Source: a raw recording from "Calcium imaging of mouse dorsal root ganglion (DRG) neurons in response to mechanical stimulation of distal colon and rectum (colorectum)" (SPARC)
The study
The authors image dorsal root ganglia (T12 to S1) kept connected to the mouse colorectum ex vivo, in warm Krebs solution, to characterise how colorectal sensory neurons respond to mechanical and chemical stimuli and where they lie.

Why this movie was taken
It is one of many recordings made to find responsive neurons, ganglion by ganglion. It shows the L6 ganglion of mouse 20200924 (saline group). The file name gives graded colorectal distension (steps from 15 to 60 mmHg); "Lyr1" probably means one focal layer, but this is not stated. VGLUT2 sensory neurons express GCaMP6f, brighter when calcium rises. Only a small share of them serve the colon. Left: widefield fluorescence, reduced in size. Right: the same field, aligned, showing each spot's rise over its baseline relative to its surroundings (black none, white 7%), lightly smoothed in space and time. It hides field-wide changes; focus shifts, movement or debris can light it up, and rings or crescents are probably dust. The 175 frames are one in 7 of 1225, so brief events can be missed. There are no time stamps; complete recordings of this series last about 30 to 35 s. Stimulus onsets and scale are not recorded. Nobody selected this recording for its content, so it may be uneventful.

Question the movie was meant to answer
Do any neurons in this ganglion change their calcium signal during colorectal distension, and if so which, when and for how long?

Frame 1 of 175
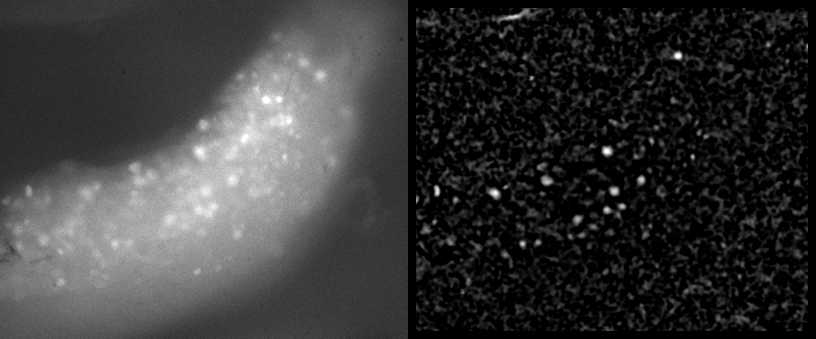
The L6 ganglion is a packed cluster of sensory cell bodies whose peripheral axons run to the viscera, skin and muscle, and whose central branches enter the spinal cord. The few that serve the colon have endings in its wall. Stretch should open mechanically gated channels there, and spikes travelling to the ganglion can invade the soma and open voltage-gated calcium channels. GCaMP6f then brightens, rising quickly and fading over roughly a second or less after a brief burst. Graded distension should therefore pick out a few somata, with low-threshold afferents joining early and high-threshold ones only at higher, potentially noxious pressures.

At the start, many VGLUT2 somata glow at differing intensities across the curved ganglion, reflecting indicator level, resting calcium and depth. About a dozen compact spots already sit above their baselines, most over bright somata in the middle and one near the ganglion's margin. These neurons may hold raised calcium from ongoing firing or earlier handling, but early indicator bleaching or a small focus settling would look similar, especially in bright cells. The crescent and the streak outside the ganglion are unlikely to be neurons. One frame cannot show a response to distension; whether these spots fade together or flicker separately will help decide.

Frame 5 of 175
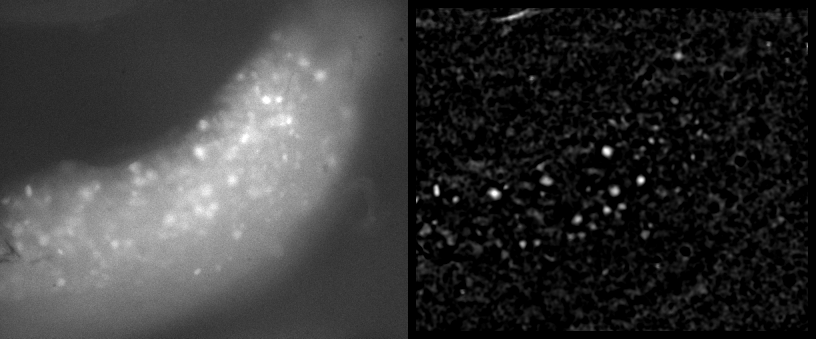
Most of the early-bright neurons hold their signal through this interval, which weakens the idea that each had just fired one brief burst. If this recording lasts as long as others in the series, the interval spans a little under a second, long enough for such a transient to fade noticeably. The somata in the middle of the ganglion stay above baseline together, with no clear new recruitment. Sustained firing or slowly clearing calcium remains possible, but a shared cause, such as bleaching or focus, probably explains so many steady cells better.

The spot at the ganglion's margin behaves differently: it stays bright at first, then dims sharply over the last two frames. A soma clearing calcium after a short burst would do this. Faint lines briefly trace the ganglion's edge beside it, but the tissue does not shift measurably here and nearby cells hold their brightness, so calcium clearance is the better explanation. Nothing yet marks a distension response.

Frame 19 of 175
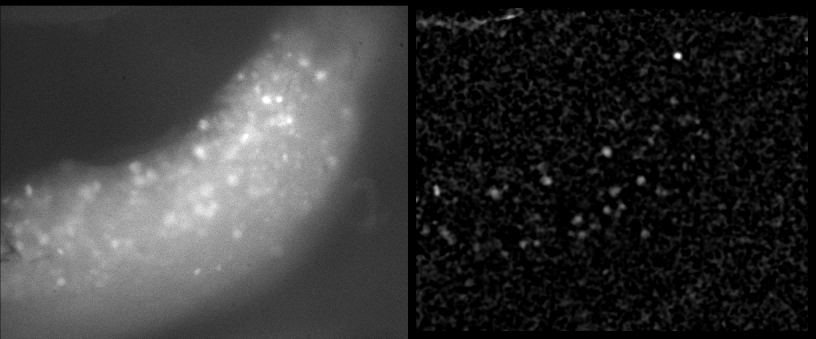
One neuron at the ganglion's margin is probably firing in repeated bursts. Its GCaMP6f signal flares again around frame 7, falls away by frames 12 to 14, then returns from frame 16 and is brightest at 18 to 19. If the recording lasts about 30 s, the last two flares are roughly 2 s apart, and the fading between them suits calcium clearing from a soma between bursts. Neighbours do not follow this rhythm and the tissue is still until frame 18, so calcium activity is likely. These flares begin before any shift and could be spontaneous; without stimulus times, this cell cannot be called colonic.

The mid-ganglion neurons stay steady until frame 17, then dim together by frame 19 as the whole tissue shifts. Such abrupt, shared loss points to a position or focus change rather than bleaching or synchronous calcium clearance. Distension probably tugged the attached ganglion: other recordings of this ganglion under the same stimulus show a first shift of similar size, although nothing here reports the pressure itself. The marginal cell had already brightened before this shift.

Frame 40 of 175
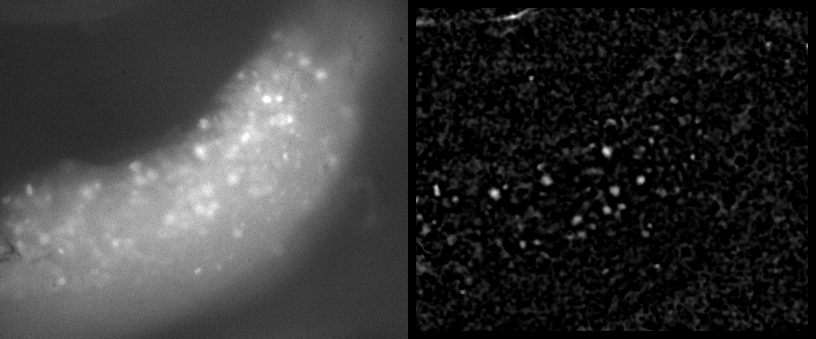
A second neuron, toward the opposite end of the ganglion, becomes active while the tissue is held displaced. Its GCaMP6f signal is absent at frame 18, visible by 20, strongest around 24 to 27, then declines in steps and is gone by 36. If the recording lasts 30 to 35 s, it rises over about a second and lasts about 3 s, so this is probably repeated spiking followed by clearance, not one brief burst. Closely neighbouring somata do not copy it, and the tissue hardly moves between frames 20 and 35, so movement explains it poorly.

The marginal neuron is faint at frames 23 to 24, then climbs to a plateau from 26 to 36 and falls to a third of it by 40. Its earlier flares were brief, so this is its first sustained firing. The tissue moves back at frames 36 to 37, so both neurons are active within the same held shift. A first pressure step could drive both while pulling on the ganglion, but the marginal cell also fired before the shift, so some of its activity is independent.

The mid-ganglion somata brighten together at frames 37 to 40 as the tissue moves back, reversing their earlier dimming. That strengthens the position or focus explanation.

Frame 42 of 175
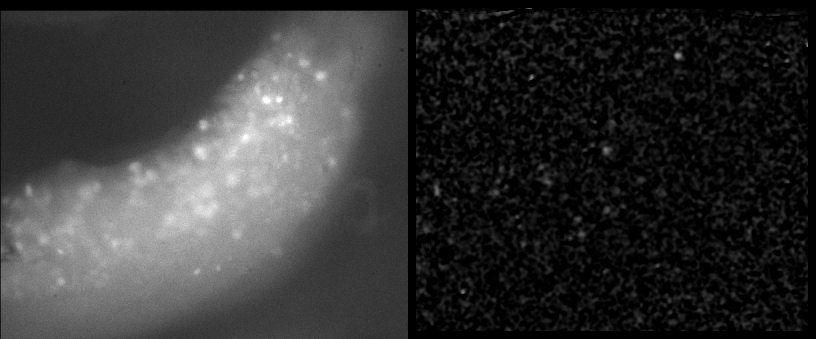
A soma at the ganglion's margin, probably the neuron followed earlier, begins to brighten again as the tissue starts a second shift. Its GCaMP6f signal is low at frames 40 to 41 and brighter at 42, while most other somata fall. If the recording lasts about 30 s, this rise takes no more than about a third of a second, fast enough for spike-driven calcium entry. It comes only about a second after its last plateau ended, so its bursts are not evenly spaced. A low-threshold afferent could answer renewed stretch like this. However, the tissue is moving, and marginal cells at another depth could sharpen as central ones blur, so the rise needs to be checked once the tissue settles.

The mid-ganglion neurons lose most of their signal together between frames 41 and 42, as the ganglion shifts and their cell bodies soften. That repeats the earlier movement-linked dimming and is too abrupt and shared to suggest calcium clearance. By frame 42 the displacement already exceeds the first held one. A higher distension step pulling harder on the ganglion would do this, but no pressure trace confirms it, and no group of colonic neurons is recruited.

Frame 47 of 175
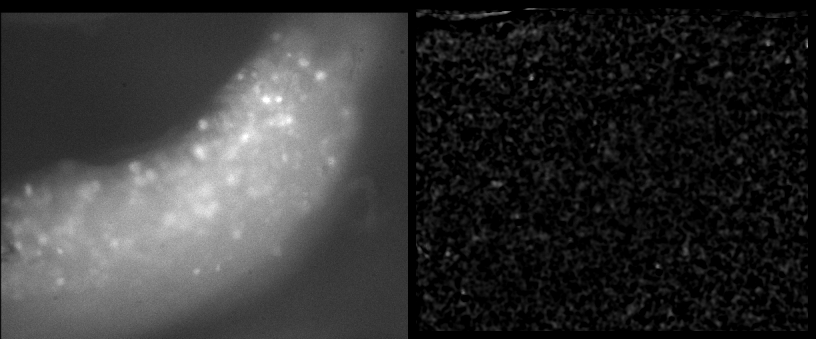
The marginal neuron probably completes a burst that began with the second shift, then clears its calcium. Its GCaMP6f signal peaks at frames 43 to 44, is down by about half at 46 and is faint by 47. If the recording lasts about 30 s, the fade takes roughly half a second. The mid-ganglion somata stay dim throughout and the tissue moves little after frame 43, so the fall happens while position is nearly steady. That answers the doubt left at frame 42: refocusing could have helped the rise, but it poorly explains a single cell fading alone.

The burst starts as the ganglion is pulled and ends while it is still held, as a rapidly adapting stretch response might. Its earlier flares without any shift mean spontaneous firing is an equal candidate. A soma toward the opposite end shows a faint rise at frames 46 to 47. It lies where the second neuron fired during the first shift, so this may be a weak renewal, still close to noise. No larger group of neurons is recruited.

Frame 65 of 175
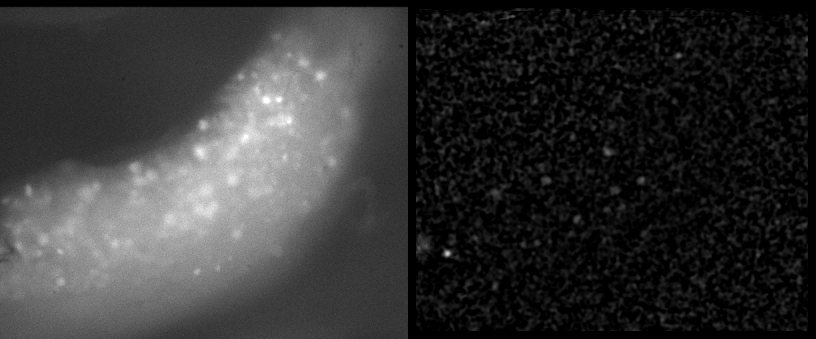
Two known neurons become active again while the L6 ganglion is still held in its second, larger displacement. The soma near the lower end, the site that fired during the first shift, shows weak activity around frames 52 to 58, then climbs from frame 62 and is the brightest cell at 65. Its rise begins before the tissue moves back, so calcium entry is more likely than refocusing, although the return may sharpen it. The marginal neuron is quiet from frame 50 and gives a small flare at 63 to 64, also before the return, so its bursting is irregular. A small soma elsewhere at the lower end flickers about once a second between frames 48 and 63, barely above noise but with the separate peaks expected of low-rate spikes.

The mid-ganglion somata stay dim while the tissue is displaced and return faintly as a group at frame 65, so position or focus again explains them. This displacement is about twice the first and is held for some 23 frames, close to 5 s if the recording lasts 35 s. A held, graded pull is what stepped colonic distension should produce, though the pressure itself is not recorded. Activity during it is suggestive, not proof, of a colonic response.

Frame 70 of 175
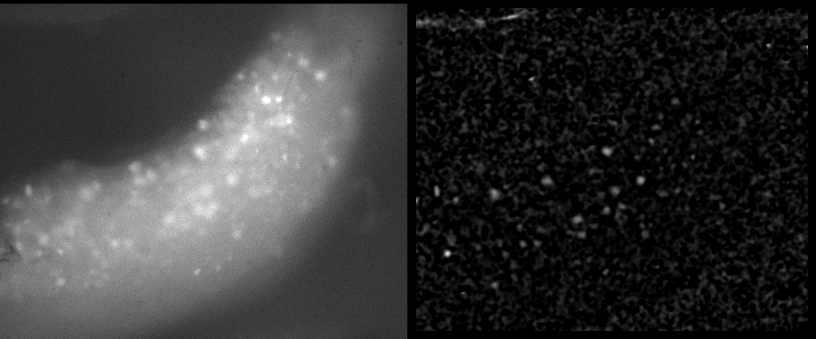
The mid-ganglion neurons regain their earlier signal together and then hold it, which fits a ganglion returning to its former position rather than a wave of firing. Most of the gain comes by frame 66, as the tissue finishes shifting, and an elongated spot near one end appears in the same step. From frame 67 the tissue is almost still and these cells stay nearly level. If the recording lasts about 30 s, that plateau spans over half a second, with no later neurons joining as a rising distension response might require.

The compact soma near the lower end keeps brightening to frame 68 and is only slightly weaker at 70. Because it was already strong when the others were still faint, and goes on rising after the tissue has settled, it probably carries its own calcium signal from continued spiking. If the shift marks a pressure step, this firing outlasts the step's end. The marginal neuron's small flare fades by frame 68 while the tissue is nearly still, as calcium clearing after a short burst would.

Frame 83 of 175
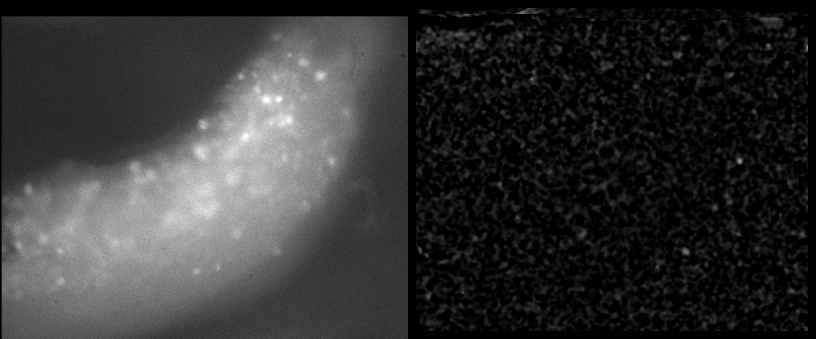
The L6 neurons show no group response as a third shift begins. The mid-ganglion somata keep nearly constant signals through frame 81, then lose them together by frame 83 as the ganglion shifts, further than in the second displacement, and many cell bodies blur. At the same time, two somata near its outer margin stand out and neighbours there look sharper, so the tissue has probably tilted or changed depth. These two lie well apart from the marginal neuron that fired earlier. That neuron brightens separately at frame 83, but as the tissue is moving, its decay must be seen before this is called firing.

The compact soma near the lower end gives better evidence of its own calcium activity. It weakens sharply between frames 70 and 73, then shows two smaller rises near 75 and 81 while its neighbours hold steady and the tissue is almost still. Calcium clearance followed by smaller bursts would fit. The small flickering soma at the same end is silent from about frame 73 to 80 and reappears at 82. Timing with the shifts is suggestive for both, but the lower-end cell also fires between them, so neither can be tied firmly to colonic pressure.

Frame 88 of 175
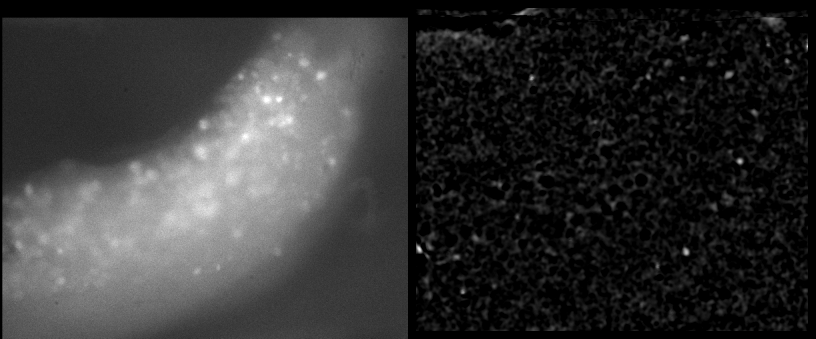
The marginal neuron probably fires one short burst as the third shift is completed, while the rest of the ganglion shows a refocused pattern. Its signal peaks at frame 84 and has mostly faded by 87 to 88, although the tissue is then held nearly still. If the recording lasts about 30 s, that fade takes about half a second. Its second-shift burst had the same form, starting with the movement and ending during the hold, as a phasic response to stretch might.

The two somata at the outer margin strengthen by frames 84 to 85 and then hold nearly level. Several other compact cells near both ends appear more weakly over the same frames and also persist. Fading by now would have favoured a brief burst, but sustained firing could look similar. The mid-ganglion cells meanwhile fall below baseline, some appearing as dark centres with faint rims, as expected when blurred cell bodies spread their light. Opposite changes in margin and middle, following the same displacement, favour a tilt or depth change over calcium influx.

A spot that also brightens steadily lies outside the ganglion, so it is probably debris and shows that displacement alone can create such signals.

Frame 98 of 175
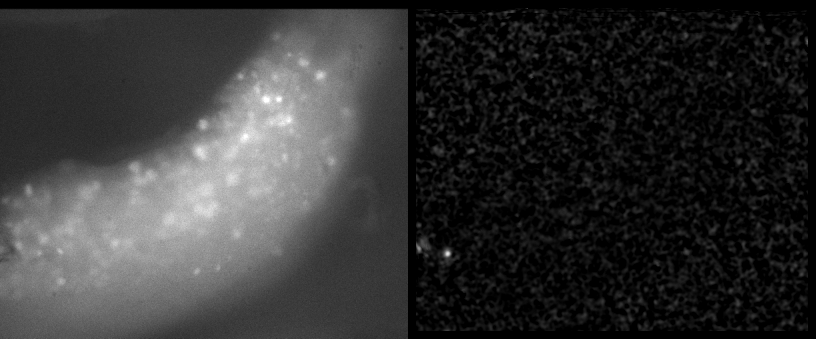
The neuron near the lower end of the ganglion shows another calcium rise of its own. Patchy signal builds around it from frames 91 to 95, before the tissue shifts. At frame 98 it stands out as a single compact soma while nearly every other cell has dropped to baseline. If the recording lasts about 30 s, that is a build-up over roughly a second, suggestive of repeated spiking. It lies at the same site as the soma that fired during the first shift and peaked around frame 68. Each of the last two rises began late in a held displacement and peaked as the tissue came back. Dark material beside it also moves, so a local optical contribution remains possible until its decay is seen.

The outer-margin somata hold their signal through frame 96, then lose it by 98 as the ganglion moves back and mid-ganglion cells sharpen. The spot outside the ganglion vanishes with them, which strengthens refocusing over sustained firing. One reappearing cell could be a stretch-sensitive afferent, but its timing does not simply follow the displacement.

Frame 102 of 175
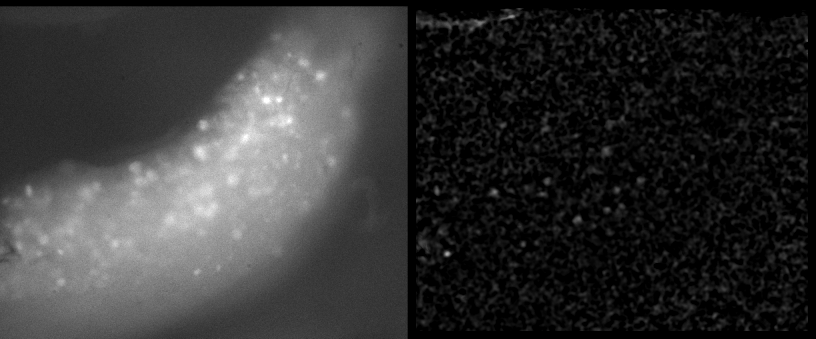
The compact soma near the ganglion's lower end holds its calcium signal briefly, then loses it steadily. Its GCaMP6f signal is strongest at frames 98 to 99 and falls by about a third to 102. The tissue is almost still over these frames and the mid-ganglion neurons do not fade with it, so calcium clearing after a run of spikes is the best explanation. The same cell peaked around the last return, and both times its rise began before the tissue moved, which makes a purely movement-linked optical change unlikely.

The mid-ganglion somata and a few toward that end return faintly together by frame 100 and persist, as after earlier displacements, so refocusing again suffices. Another soma near the same end, the small one that flickered during the second shift, rises weakly at frames 99 to 101 and is gone by 102 or soon after. The repeat at the same site makes a brief burst likelier than noise. These are individual cells active around the shifts, not a recruited group.

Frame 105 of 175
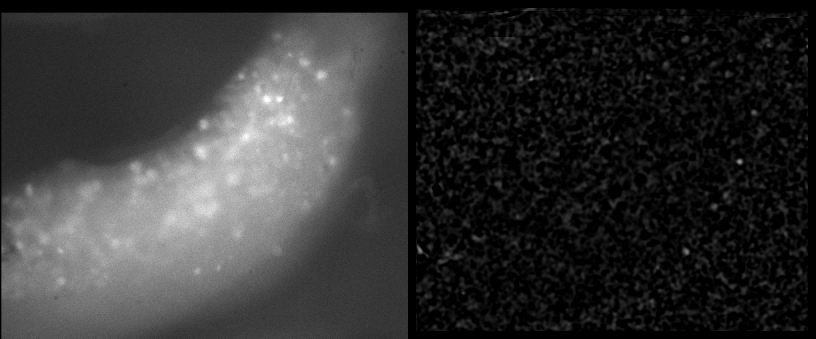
The L6 ganglion is displaced again, and its neurons switch once more from the mid-ganglion pattern to the outer-margin pattern, with no clear new firing. The mid-ganglion somata weaken from frame 103, are faint at 104 and have gone by 105 as the tissue shifts. Several separate somata along the outer margin then appear together within a single frame. The same exchange followed the displacement near frame 83, so a tilt or depth change explains it better than one group of neurons falling silent as another fires. If the recording lasts about 30 s, this displacement comes roughly 4 s after that one.

The compact soma near the ganglion's lower end goes on fading and is barely visible at 105. About half of its signal at frame 98 is lost by 104, before this shift, which is good evidence of calcium clearance; only the last of the fall overlaps the movement. The outer-margin somata are not the marginal neuron that burst earlier. That neuron shows at most a faint rise at 105, too weak to call a response to the new pull.

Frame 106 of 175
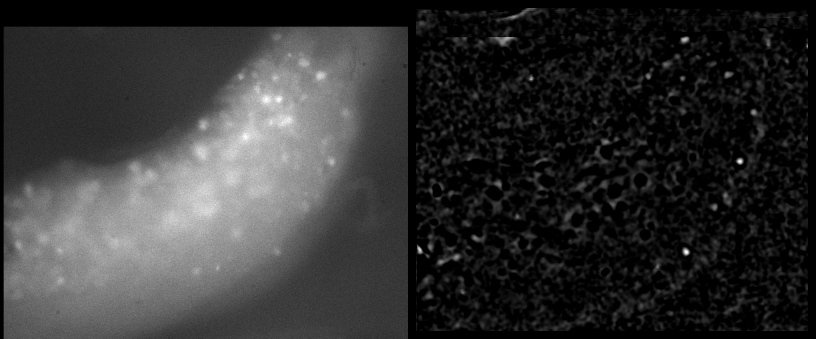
The L6 ganglion undergoes its largest displacement yet, and its neurons take up the same pattern as at frames 84 to 88. Two somata at the outer margin strengthen sharply in one step, roughly 0.2 s if the recording lasts about 30 s. Fainter cells near both ends join them, while the mid-ganglion somata sink below baseline as dark centres with dim rims, as blurred cell bodies should.

The spot outside the ganglion, probably debris, brightens again in the same step. Calcium entry could be this fast, but it would not recruit debris or dim the middle of the ganglion. A repeat of the whole arrangement makes the sustained firing I left open at frame 88 less likely: these margin cells probably come into better focus whenever the tissue sits in this position.

This is the fourth shift and each has been larger than the last, as expected if rising steps of distension pull on the ganglion through its nerve. The cause is still inferred, since no pressure is recorded. The marginal neuron shows only a faint rise, so no neuron gives a convincing independent response here.

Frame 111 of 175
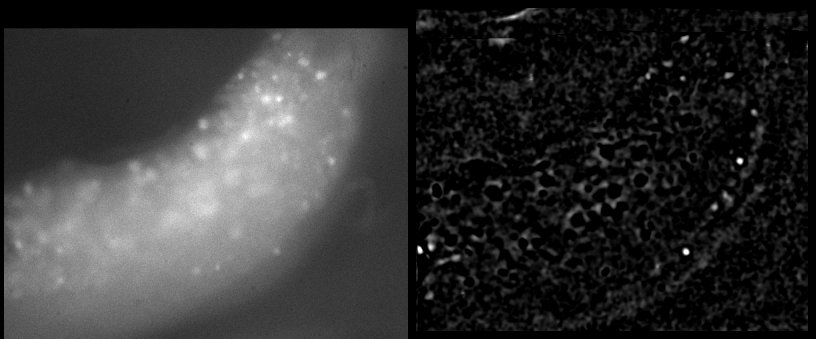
The L6 neurons hold the displaced pattern with no new calcium response. The two outer-margin somata strengthen slightly and then stay nearly level through frame 111, as do the fainter cells near both ends. If the recording lasts about 30 s, this plateau covers almost a second. The marginal neuron's earlier burst lost about half its signal within a few tenths of a second, so one brief burst does not explain these steady cells. Sustained firing could, but the mid-ganglion somata stay below baseline with slightly clearer rims, and a diffuse band develops along the ganglion's outer edge. Both changes suggest the tissue settled a little further into this position after frame 106.

No margin soma flares or decays separately from its companion. A small burst could be hidden beneath the refocused signal, so this is weak evidence of silence. A distension response remains unshown.

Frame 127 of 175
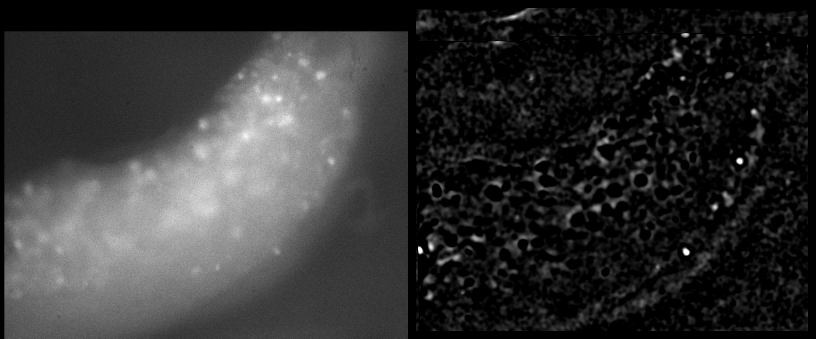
The marginal neuron probably fires again late in the longest pull, while most L6 neurons hold the displaced pattern. Its site brightens briefly around frame 121 and fades by 124, then rises more strongly from 125 to 127. The tissue moves almost imperceptibly over these frames, and the outer-margin cells do not copy the brief flare, so calcium activity is more likely than refocusing, although blurred neighbours make the signal patchy. If the recording lasts about 30 s, over two seconds pass at this pressure position before it fires, unlike its bursts at the start of the second and third shifts.

The two outer-margin somata remain nearly level through frame 127, about 2.7 s after frame 111. A single burst should have cleared by now, while steady firing would have to hold unusually constant in both cells. The mid-ganglion somata also stay below baseline, with dark centres and slightly clearer rims, so an altered focus still explains margin and middle together. The neuron at the lower end stays dark until a faint signal at 127; in this position it may be out of focus, so its silence is weak evidence. No broad group is recruited.

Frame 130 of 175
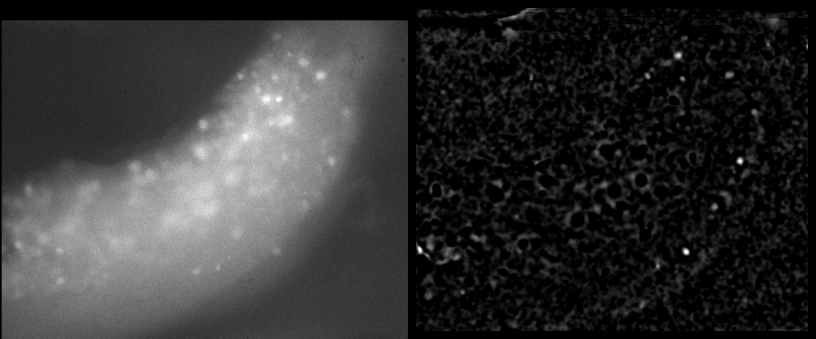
The marginal neuron reaches the peak of a renewed burst just before the L6 ganglion returns from its long displacement. Its signal is strongest at frames 129 to 130, having risen while the tissue was still held, and its site now looks like one compact soma as the patchy signal around it clears. It lies at the same place as the neuron that fired early in the recording. Calcium entry during spiking fits the rise; the return may have sharpened its outline.

The rest of the ganglion loses the displaced pattern together rather than through separate calcium decays. The two outer-margin somata hold through frame 128, then weaken in parallel by 130. The dark-centred mid-ganglion somata rise back toward baseline and the diffuse band along the outer edge fades. Margin and middle moving in opposite directions as the tissue shifts again fits refocusing better than two neurons stopping firing at once.

Near the lower end, diffuse signal gathers around the other active neuron at frame 130, but it is not yet a distinct soma. If the hold marks the highest pressure, the marginal cell fired late in it, which is suggestive but not a clear step response.

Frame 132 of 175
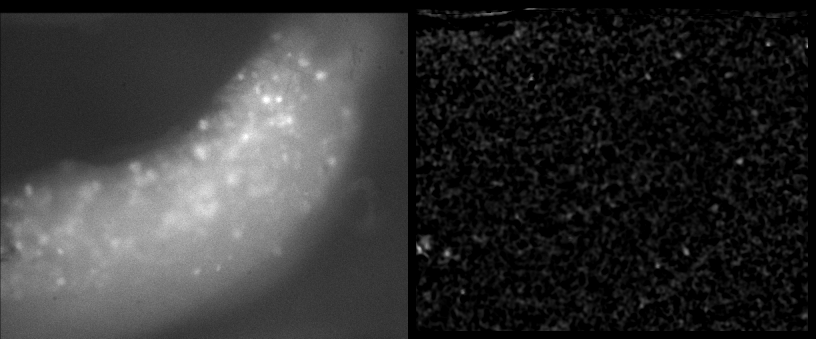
The neuron near the lower end probably fires again as the L6 ganglion returns from its long displacement. It emerges from diffuse signal at frame 130 as a compact soma by 131 to 132, at the site that was active around earlier shifts. The tissue is moving and dark material lies beside it, so refocusing could contribute. Other spots at that end, including the brightest one beside the dark material, weaken over the same steps, so the rise is not shared by its surroundings.

The marginal neuron at the opposite end falls by about half from frame 130 to 132, about a third of a second if the recording lasts 30 s. Calcium clearance could be this fast, but the return of the tissue overlaps it.

The two outer-margin somata and the fainter cells near the upper end dim in parallel to faint traces, and the dark-centred mid-ganglion somata fill in. Calcium clearance could dim the margin cells this quickly, but it would not restore the middle too, so refocusing remains the better explanation. Baseline now looks like an intermediate position between the two patterns, so the raised mid-ganglion signals at the start probably reflected position rather than elevated calcium.

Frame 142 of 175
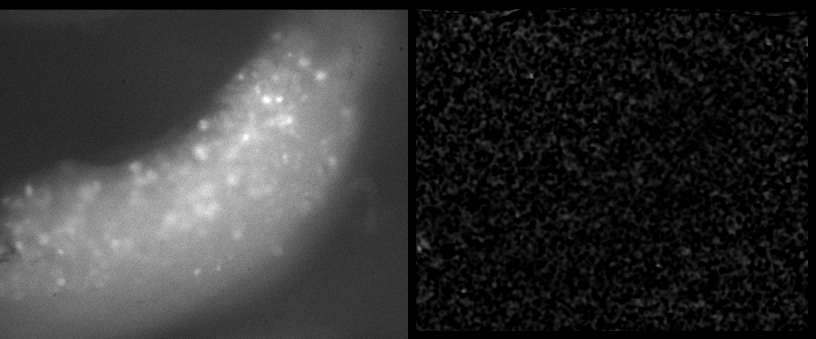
The neuron near the lower end clears its calcium while the L6 ganglion drifts only slowly, and no cell gives a convincing new burst. Its soma is distinct at frame 133, about half as bright at 135 and lost by about 137. If the recording lasts about 30 s, the fall takes roughly 0.7 s. The patch beside the dark material outlasts it and the tissue barely moves over these frames, so clearance after spiking explains the loss better than settling. The marginal neuron's last signal also fades out by about frame 138.

The last traces of the two outer-margin somata fade gradually, in keeping with slow refocusing. If the recording lasts about 30 s, the stretch covers roughly 1.7 s. It is more informative than the silent periods during displacement, because refocused signal hides little here, although weak firing or cells outside this focal layer could still be missed. A faint spot among inner-margin somata at frames 134 to 135 barely exceeds noise. With the tissue released, active neurons falling quiet would fit the end of a pressure step, but no pressure is recorded.

